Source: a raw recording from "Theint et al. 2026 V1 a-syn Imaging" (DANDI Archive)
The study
Lewy body dementias involve alpha-synuclein aggregates in cortical neurons. The authors inject primary visual cortex (V1) of Thy1-jRGECO1a mice with alpha-synuclein pre-formed fibrils, which seed aggregates, or a control solution, and image the awake mice through a cranial window over the following months.

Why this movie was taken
It is one of many recordings of spontaneous and visually evoked activity; nobody chose it for what it shows. Here the awake, head-fixed mouse faces a black screen 5 months after injection; the file does not say which injection. Two-photon imaging of upper-layer V1. jRGECO1a brightens in neurons and their processes when they fire; it does not report aggregates. Left: fluorescence. Right: rise above baseline (dF/F against each pixel's 30th percentile, black 0% to white +60%, smoothed); its faint flickering grain is photon noise. The clip covers 0 to 59.6 s, 150 frames, each averaging 4 raw frames taken at 10 per second, so brief events are blurred. It is an excerpt (raw frames 753-1352 of 3000). Pixels 1.1 µm. Frames are rigidly aligned; motion in depth and bleaching are not corrected. The picture may be rotated or mirrored.

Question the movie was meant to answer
What spontaneous activity, if any, do neurons in this field show, where and when?

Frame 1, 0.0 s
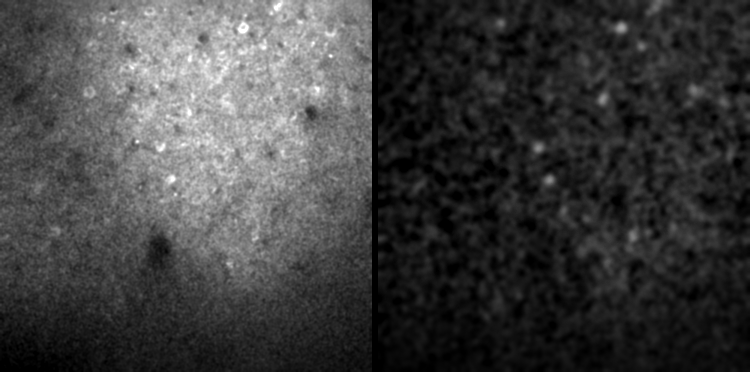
This is a patch of awake mouse visual cortex in which Thy1-driven jRGECO1a labels mainly excitatory pyramidal neurons. Spikes open voltage-gated calcium channels, and calcium binding brightens the sensor. In Thy1-jRGECO1a lines the response halves within roughly 0.11 to 0.18 s after the last response peak (PMC6181368), so a short burst fits inside one 0.4 s average and a cell that stays bright over several averages is probably still spiking. Some cell bodies appear as rings because the sensor fills the cytoplasm and is largely excluded from the nucleus. The haze between them is neuropil, the mesh of dendrites and axons, while the dark gaps are probably blood vessels and unlabelled cells.

With only a black screen ahead, firing should come mostly from recurrent cortical input, thalamic drive and the animal's arousal or movement. The recording asks how this internally generated activity looks five months after injection; aggregates themselves are invisible here, and the injection is unknown.

At this moment activity is sparse. A handful of scattered neurons are modestly above baseline, including the bright ring-shaped cell near the field's edge and two neighbouring bright cells near the centre. The neuropil is also raised by about 8%, so the network is probably receiving some shared input, but most labelled cell bodies do not respond and this is no population-wide discharge. Since the excerpt starts mid-recording, these cells may be rising or already decaying. Dim margins limit what can be detected there.

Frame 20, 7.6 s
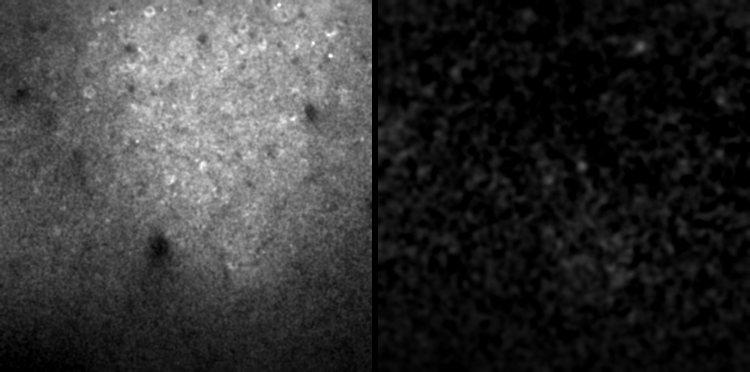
Different neurons fire in turn here rather than the field firing together. The two central cells active at the start peak at 0.4 s with a third cell beside the large dark gap, then fade. Another central neuron brightens by 1.2 s, quiets by 2.4 s, rises again at 3.6 s and stays raised for about 2 s, alone at 5.2 s. That is much longer than the sensor's decay, so it probably keeps spiking. One cell toward the edge is likewise raised almost continuously from the start to 3.6 s, while a neuron at the field's margin reaches the top of the scale at 4.8 s. At 6.4 s a cell in the better-lit area gives another strong, brief transient that has gone by 7.2 s. Such partly overlapping activity probably reflects sparse recurrent input, though the central three coinciding at 4.0 s does not establish an ensemble.

Neuropil rises by about 6 to 10% at 2.0, 3.6, 4.8 and 6.0 to 6.4 s and returns to near baseline between. The rise at 4.8 s is confined mostly to the better-lit half, so shared input is not always field-wide. Arousal could contribute. The pattern of cells and vessel gaps stays the same through these swings, so they are not explained by a change of focus.

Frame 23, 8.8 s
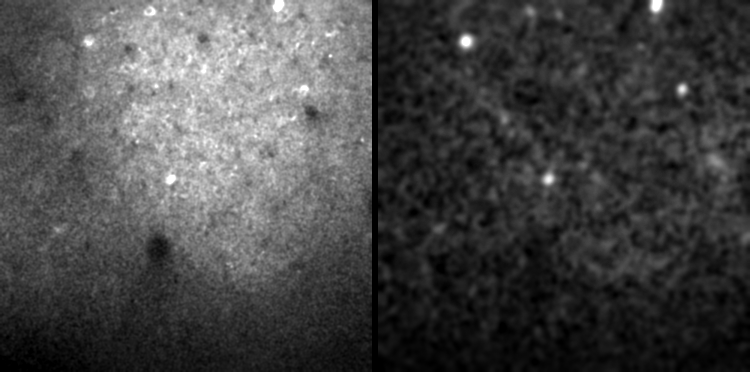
The network moves from a quiet spell into a brief rise in activity in which several separated neurons fire nearly together. At 7.6 and 8.0 s almost nothing is active. At 8.4 s the neuropil lifts across most of the field, one cell in the well-lit area brightens, and a central neuron and a cell at the field's edge start rising. By 8.8 s those last two are much brighter, joined by two distant neurons, while the first cell is back near baseline. Neuropil is then about 11% above its resting level.

Strong cell-body signals on a weak neuropil rise suggest shared input that pushed only a few neurons into bursts, perhaps with arousal or movement. Most labelled cells do not respond visibly, so this is sparse co-activation rather than a population-wide discharge. The vessel gaps and resting cells show no focus change as the event builds, so both the neuropil lift and the four scattered somatic rises are best read as calcium.

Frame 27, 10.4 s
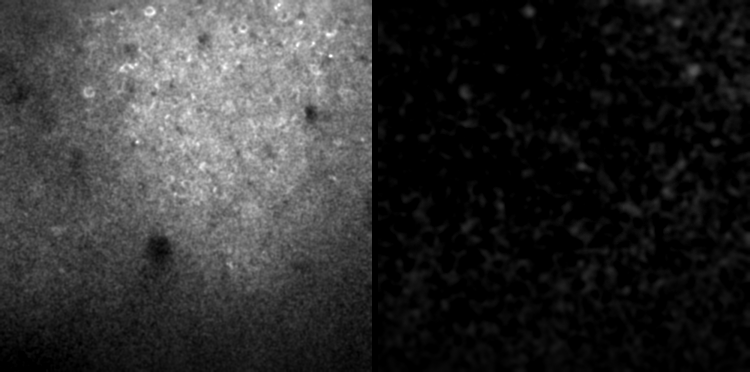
The co-active group breaks up, with each neuron following its own time course, and activity passes to a weaker, mostly different set before the field goes quiet. Three of the four neurons weaken by 9.2 s, losing about a quarter to a half of their signal, as expected when firing slows and calcium is cleared. The edge neuron stays near the top of the scale through 9.6 s, is weaker at 10.0 s and has almost gone by 10.4 s, which probably means continued spiking rather than slow decay. The central neuron holds at 9.6 s as neuropil recovers from a dip. By 10.0 s several other scattered cells are modestly active, including a neighbour of the central neuron, consistent with shared drive recruiting changing subsets.

At 10.4 s nearly all somatic signal disappears and neuropil falls from about 7% above baseline to baseline. The cells and vessel gaps are otherwise unchanged, so this quiet is best read as a real drop in firing and shared input. Loss within 0.4 s is fast enough for this indicator.

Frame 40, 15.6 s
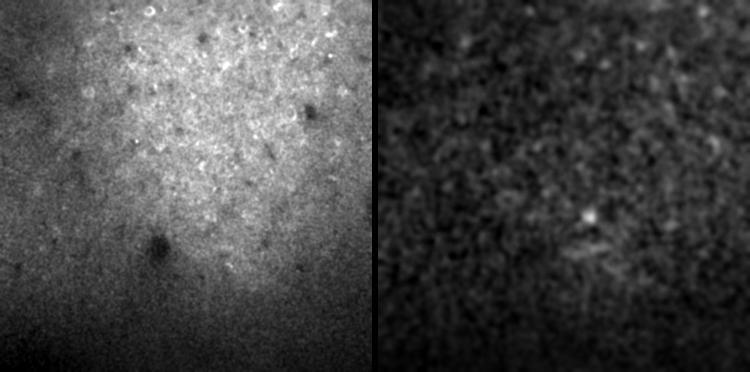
Firing stays sparse and keeps changing hands, with single neurons or small groups active while neuropil swings between low and modestly raised. In the quiet after 10.4 s a ring-shaped neuron near the edge fires alone at 10.8 s with neuropil at baseline. It bursts again at 12.0 s on a 6% neuropil rise and is back near baseline by 12.8 s. At 13.2 s a broader rise of about 8% brings up to five scattered neurons modestly above baseline together. At 14.0 s two nearby central neurons light up although the neuropil has dropped, so local firing does not need a field-wide rise; both are largely gone by 14.8 s.

At 15.2 s one neuron near the dim part of the field fires while neuropil is still close to baseline. It stays raised at 15.6 s as neuropil lifts to about 11% and several others rise weakly, perhaps through shared input or arousal. Its burst therefore starts before the field-wide rise. The elongated patches beside it could be dendrites or motion; compact somatic transients remain the safest evidence of firing.

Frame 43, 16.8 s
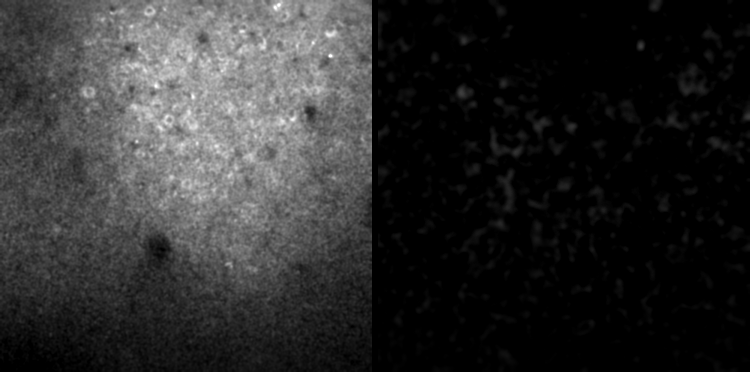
The weak field-wide rise ends and activity narrows to a few neurons before almost all signal disappears. The neuron near the dim region drops sharply by 16.0 s and cannot be picked out by 16.4 s, consistent with a short burst followed by calcium clearance. A neuron in the better-lit area, only slightly raised at 15.6 s, strengthens at 16.0 s as neuropil falls, holds through 16.4 s and is faint by 16.8 s. Its later peak suggests its own spiking continued after the shared input had waned. Two other cells near the field's edge brighten briefly, one at 16.0 s and the other at 16.4 s.

By 16.8 s neuropil is slightly below baseline and no cell clearly fires. The fine pattern of cells has begun to change at this moment, so a small shift in focal plane is probably starting. Reduced drive and depth movement may both contribute to this quiet; the faint patches remaining are not convincing activity.

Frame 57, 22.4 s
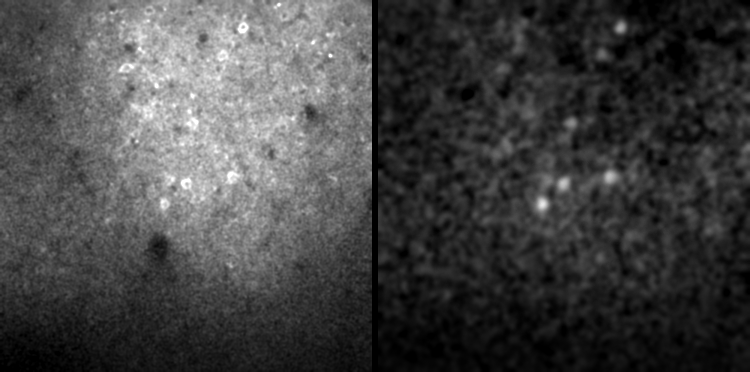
After one more weak shared rise the field goes through its longest and deepest quiet so far, then several neurons fire together on a field-wide neuropil rise. At 17.2 s neuropil is raised about 7% with a few modestly active cells. It then sinks steadily, reaching about 13% below its baseline at 21.6 s, and almost nothing stands out except one small transient near the field's edge at 20.4 s. At 22.0 s the field is still silent. One average later, at 22.4 s, neuropil is about 9% above baseline and three central neurons shine as bright rings; a fourth nearby and two toward the edge are weaker, and most labelled cells remain unremarkable.

This resembles the co-activation at 8.8 s but starts from a deeper trough, so the network switches state within 0.4 s. Shared recurrent or arousal-linked input probably returns abruptly and pushes only a few neurons into bursts; which cell fired first is unresolved.

A focus shift accompanies this lull. The fine pattern of cells departs from normal between 16.8 and 22.0 s, even at 17.2 s while neuropil is still raised, and returns at 22.4 s. The shift may deepen the trough and, with the lull, could share a cause such as a change in posture.

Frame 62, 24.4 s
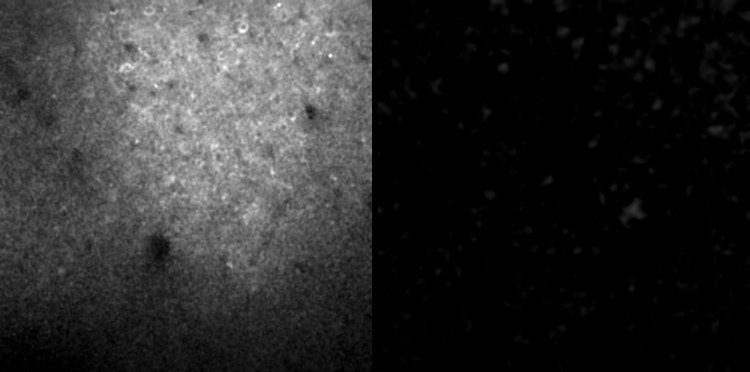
The shared event peaks and then breaks up, with neurons dropping out at different times before the field falls quiet. At 22.8 s the neuron near the field's edge and one in the well-lit area, both already rising at 22.4 s, strengthen further. Both fall steeply by 23.2 s, as expected after a brief burst, while two of the central neurons stay raised until 23.2 s and fade by 23.6 s. Neuropil peaks only at 23.2 s, about 13% above baseline and its highest so far, when most cell bodies are already falling. Dendrites and axons are therefore still carrying calcium, probably from continued input and from firing outside the imaged cell bodies. At 24.0 s one central neighbour, only weakly raised at 22.8 s, stands out alone as neuropil falls, so its firing needs no strong field-wide rise.

By 24.4 s neuropil is about 3% below baseline and no cell clearly fires. The fine cell pattern changes slightly at that moment, so a small focus shift may contribute, but the edge neuron's resting ring remains visible, supporting real calcium decay there.

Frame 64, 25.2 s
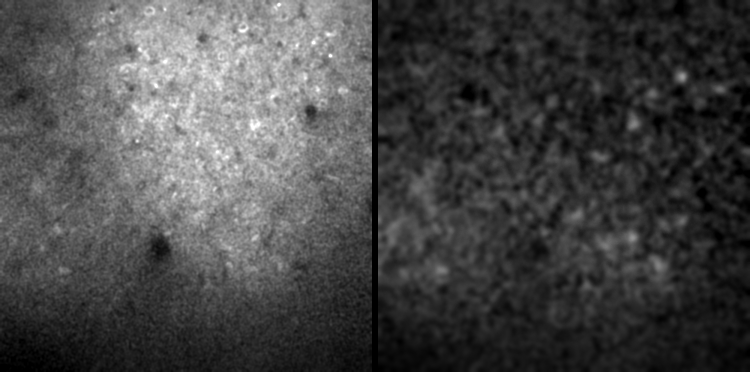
Activity returns mainly in the neuropil, with only modest cell-body signals rather than another strong co-activation. At 24.8 s neuropil lifts on the side away from the brightest part of the field but hardly along the opposite side. By 25.2 s it is raised everywhere, by about 7 to 8% on that weaker side and up to 18% on the leading side and toward the dim region. The average lift is as large as at 22.4 s, yet no cell approaches the bursts seen then. A small central patch, faintly visible at 24.4 s, persists at 24.8 s and has faded by 25.2 s, when several scattered cells elsewhere are weakly raised.

Shared input, perhaps arousal-linked, could raise calcium in dendrites and axons while leaving most cell bodies with few or no spikes. Input size in the neuropil therefore does not predict how many cells fire. The uneven start might reflect spreading or regionally biased input, but two time points cannot establish a wave. The cell and vessel pattern is back to normal by 25.2 s, so this lift is not a focus change.

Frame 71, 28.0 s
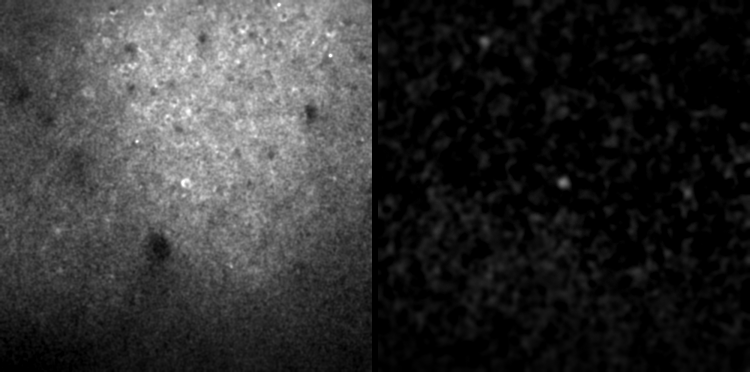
Several neurons again burst nearly together on raised neuropil, but they join in sequence. One cell beside the central group is weakly active at 25.6 s, when neuropil has dipped, stays raised at 26.0 s and peaks at 26.4 s. A second neuron, in the better-lit area, peaks at 26.0 s and is already weakening at 26.4 s, when about five others brighten, most strongly one near the edge. Neuropil is then about 13% above baseline. Shared input probably recruits neurons at slightly different times, although two early cells do not show that they triggered the rest. The second neuron was weakly raised at 25.2 s too, making that earlier spot more credible as firing.

By 27.2 s the cell bodies are near baseline while neuropil is still about 8% up, so the bursts end before the shared input does. At 28.0 s neuropil reaches baseline while one central neuron shines as a compact ring, so its firing needs no field-wide rise. The fine cell pattern changes slightly then, so a small depth shift may exaggerate the surrounding quiet.

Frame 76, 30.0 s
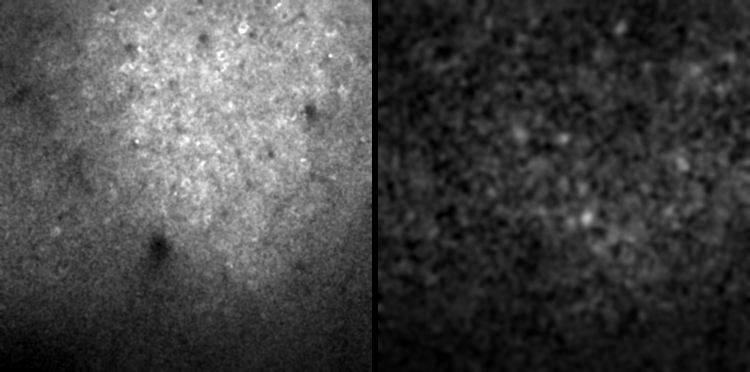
The network falls almost silent, then activity returns in two weak neuropil rises that recruit different neurons. By 28.4 s neuropil is about 4% below baseline and the lone central neuron is barely raised, yet its resting ring is still visible, so this is probably real calcium decay after a brief burst. Neuropil starts to recover at 28.8 s and lifts at 29.2 s, mostly in the better-lit half, as another central neuron brightens sharply and several others rise weakly. One of these, in the well-lit area, peaks at 29.6 s while neuropil falls, so its own firing probably outlasts the shared input; it is near baseline by 30.0 s. Neuropil then rises again more widely, to about 10%, with a mostly new group weakly active and one neuron below the centre strongest.

This fits fluctuating shared input, perhaps arousal-linked, catching whichever cells are closest to threshold. A slight change in the cell pattern at 28.4 to 28.8 s has reversed by 29.2 s, so a small focus shift may deepen the lull but does not explain the two later rises. A ring that is conspicuous near the edge at 30.0 s is only modestly above baseline, so at most it fires weakly.

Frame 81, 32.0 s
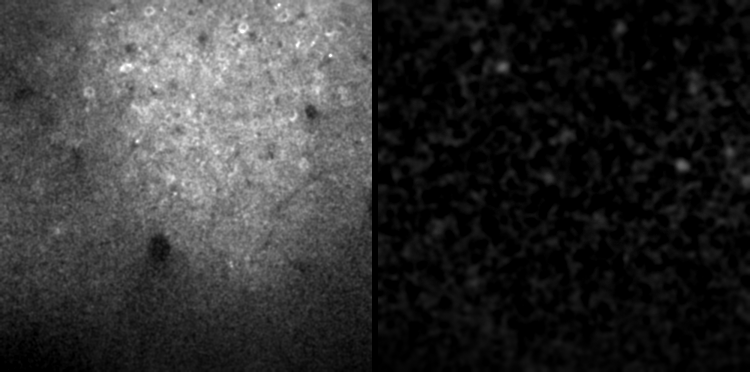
One neuron below the centre fires a stronger, longer burst than the cells around it. Already the strongest weak cell at 30.0 s, it jumps to the top of the scale at 30.4 s as neuropil rises across most of the field. Two nearby neurons join at 30.8 s, with a weaker one toward the dim region. All three fade over the next 0.4 to 0.8 s, but the first weakens only partly by 31.2 s and strengthens again at 31.6 s, when neuropil has more than halved. Since this indicator decays within a fraction of a second, the cell probably kept spiking, with a renewed burst at the end, after shared input waned. The neighbours' later rise could reflect common drive or local recurrent connections; the order does not show that it recruited them.

By 32.0 s this neuron has dropped to baseline within one average and neuropil is close to baseline, leaving a few faint cells. The cells and vessel gaps look the same as before, so calcium clearance after firing stops is enough to explain the abrupt quiet.

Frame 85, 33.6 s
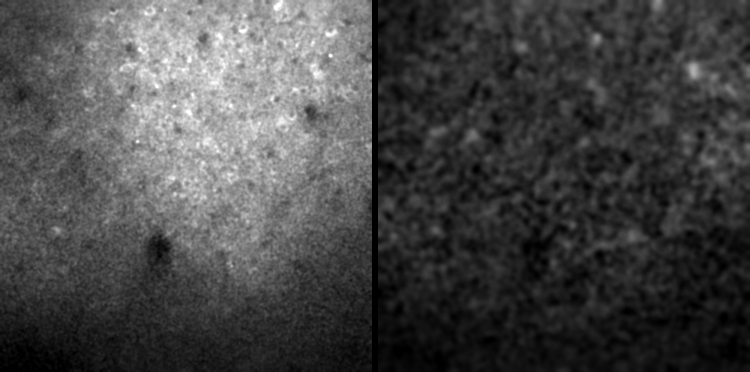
Neuropil recovers gradually from the quiet, with individual neurons firing at different stages rather than as one group. While neuropil is still near baseline, one neuron toward the field's edge strengthens from 32.0 to 32.4 s as a compact ring, again showing that a cell can fire without a field-wide rise. By 32.8 s it has halved as neuropil lifts, while a central neuron brightens abruptly with a few weaker cells around it. The central neuron dims by 33.2 s and is near baseline by 33.6 s, fitting a brief burst. Neuropil keeps rising, to about 12%, at similar strength over the whole field, and another cell in the better-lit area becomes modestly active.

Shared input, perhaps arousal-linked, is probably growing but stays too weak to drive many neurons into bursts. The vessel gaps and cell pattern do not change between 32.4 and 32.8 s, so the edge cell's loss and the neuropil lift are best read as calcium changes.

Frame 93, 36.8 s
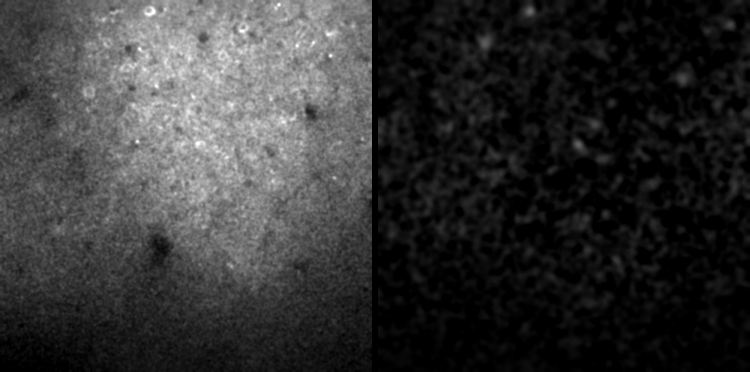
Successive bursts pass between different neurons while shared input rises and falls. The cell that was modestly active at 33.6 s reaches the top of the scale at 34.0 s, when neuropil is raised across most of the field and a second neuron joins it. Both are near baseline by 34.8 s. A neuron nearer the dim flank is then weakly active and brightens strongly at 35.2 s, with a few weaker cells, and has faded by 35.6 s.

At 36.0 s activity becomes regional. One neuron at the margin of the well-lit area goes to the top of the scale with a second near it, while neuropil there rises about 14% and stays at 0 to 3% over the centre and dim parts. At 36.4 s that neuron has halved and about three others in the well-lit area brighten on the same local lift. Some input is therefore probably regionally biased. Uneven depth movement is a less likely cause, because the cell and vessel pattern does not change. By 36.8 s activity is faint with that pattern still steady, a convincing real drop in firing.

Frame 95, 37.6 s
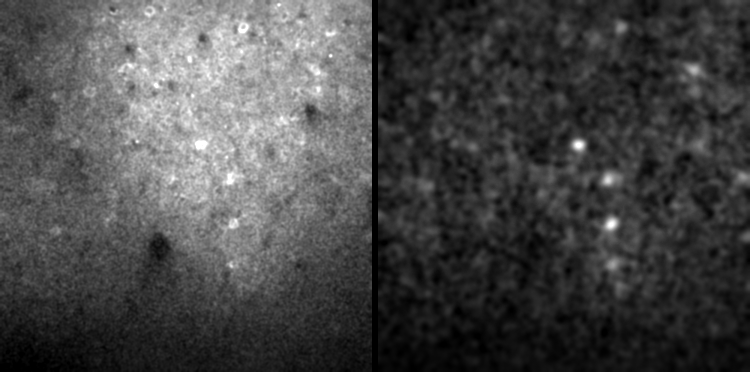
A group of neighbouring neurons bursts on returning shared input, led by one central cell. That cell, faintly raised at 36.8 s, jumps to the top of the scale at 37.2 s as neuropil begins to lift, and stays there at 37.6 s, so it probably kept spiking rather than firing a single short burst. Two neurons between it and the dim region, slightly raised at 37.2 s, then brighten strongly, and a fourth beyond them rises weakly. Neuropil is by now raised about 11% across most of the field, while a few cells near the edge respond modestly.

Growing common input that reaches threshold at different times is the simplest reading. Local excitation could add to it, but the lag does not show that the first cell recruited the others. The vessel gaps and resting cells show no focus change, so the rise in the two followers is convincing firing even though they are faint at rest.

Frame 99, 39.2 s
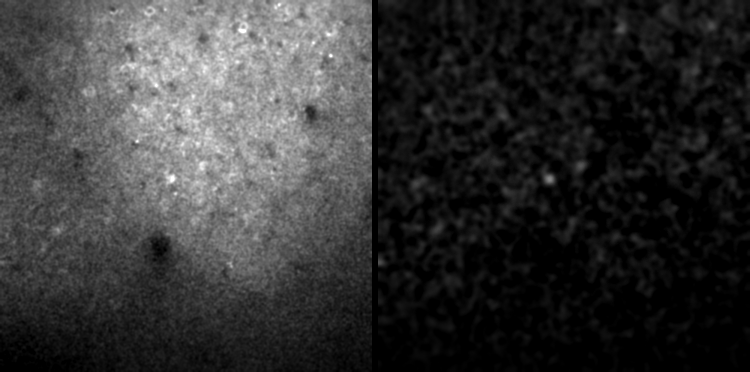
The central group does not stop together. Its cells fade at different rates while nearby neurons take over, until shared drive falls away. The lead cell and its farther follower are dimmer by 38.0 s, but the nearer follower holds. Meanwhile a neuron near the field's edge bursts briefly and a small cluster closer to the large dark gap rises weakly. By 38.4 s the farther follower is gone, the nearer one persists, and a new neuron brightens above the group. The signal beside the lead cell is now elongated and slightly displaced, so a neighbour has probably joined or replaced it. One cell in the weak cluster peaks at 38.8 s as most of the others wane.

This staggered turnover fits lingering common or local recurrent input catching cells at different times, and the order does not show a relay. At 39.2 s neuropil drops from about 10% to 3% above baseline and only that last cell clearly remains. The vessel gaps and cell pattern are unchanged, so shared input has probably fallen for real.

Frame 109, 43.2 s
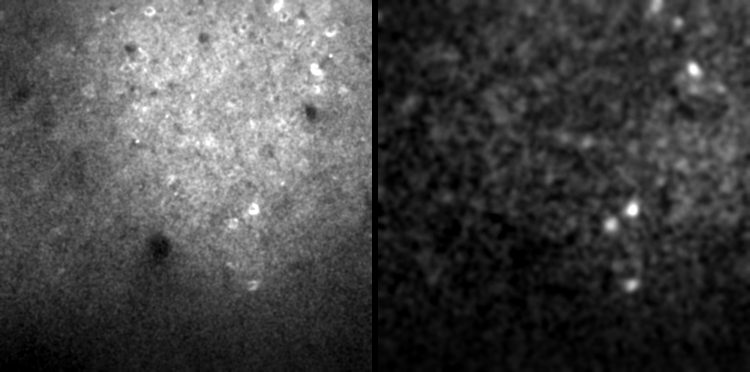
The network passes through another quiet, shallower than the one before 22.4 s, recovers weakly, then fires in another sparse co-activation. At 39.6 s the neuron remaining at 39.2 s has faded, and a central neighbour fires nearly alone. By 40.4 s it too has faded and neuropil is about 7% below baseline, with little change in the cells and vessel gaps, so reduced input probably explains the lull.

At 40.8 s, with neuropil only back at baseline, two neurons in the well-lit area burst, one strongly. Neuropil reaches about 6% by 41.6 s, but few cell bodies respond. At 42.4 s it has dropped again, yet the neuron that outlasted the others at 39.2 s bursts a second time, so its firing needs no strong field-wide rise.

The next group starts at 42.8 s, when that neuron is still bright and four others rise. By 43.2 s it has weakened, while three neurons toward the dim region and two near the opposite edge shine over neuropil raised about 13%, strongest along one flank. Shared, perhaps regionally biased, input probably brought these separated cells to threshold. The main gaps and several resting rings have changed little, which favours real firing over refocusing.

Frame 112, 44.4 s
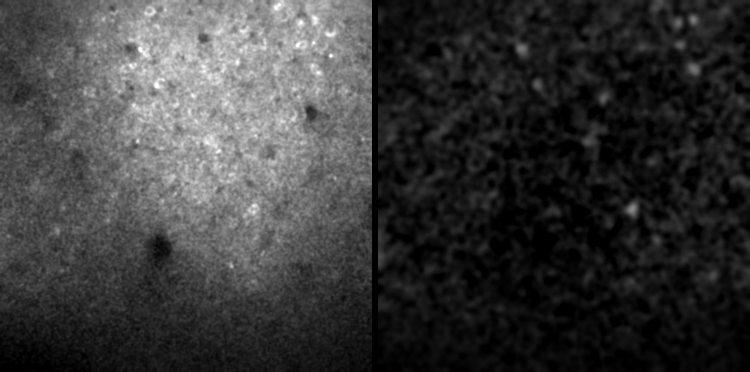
The co-active group breaks up cell by cell, and one central neuron outlasts the rest. The strong neuron near the edge of the well-lit area halves by 43.6 s as neuropil dips, fitting a brief burst followed by calcium clearance. Of the three neurons toward the dim region, the farthest stays raised at 43.6 s and is largely lost by 44.0 s. The brightest stays near the top of the scale through 44.0 s, while neuropil is still about 8 to 9% above baseline, so it probably keeps spiking on lingering shared input. Its neighbour dips at 43.6 s and recovers at 44.0 s. The cell and vessel pattern does not change in between, so renewed firing is the simplest reading.

By 44.4 s neuropil has fallen to about 5% above baseline and only weakly active scattered cells remain. The persistent neuron has lost nearly half its signal but its ring is still discernible, favouring real calcium decay. This is a decline rather than full quiet.

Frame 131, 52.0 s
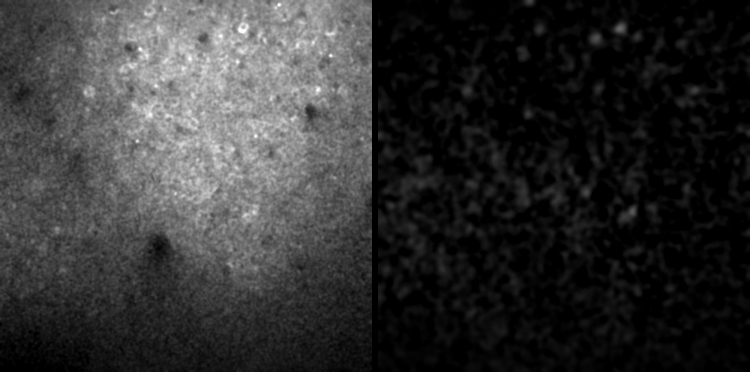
The network stays active in single neurons and one shared rise, falls into a lull, and its shared activity then recovers without recruiting many cells. At 44.8 s two separated neurons burst, one of them far from the central group, and both are faint by 45.6 s, when neuropil is at baseline. At 46.4 s neuropil jumps about 11% across the field and a few neurons brighten. One of these, only faintly raised at 44.4 s, peaks at 46.8 s as neuropil falls, and two other central cells take over at 47.2 s.

By 48.0 s no cell body is convincingly active and neuropil lies about 7% below baseline, as low as at 40.4 s. The vessel gaps and cell pattern change little, so withdrawn shared input is the likelier cause.

One neuron fires briefly at 48.8 s as neuropil returns to baseline. Neuropil then creeps up to about 6% at 51.2 s, when one neuron toward the dim region bursts with a weaker neighbour. Such diffuse input apparently stays below threshold for most neurons. By 52.0 s it is falling again; a conspicuous ring-shaped neuron near the edge is only modestly above baseline, so it fires weakly at most.

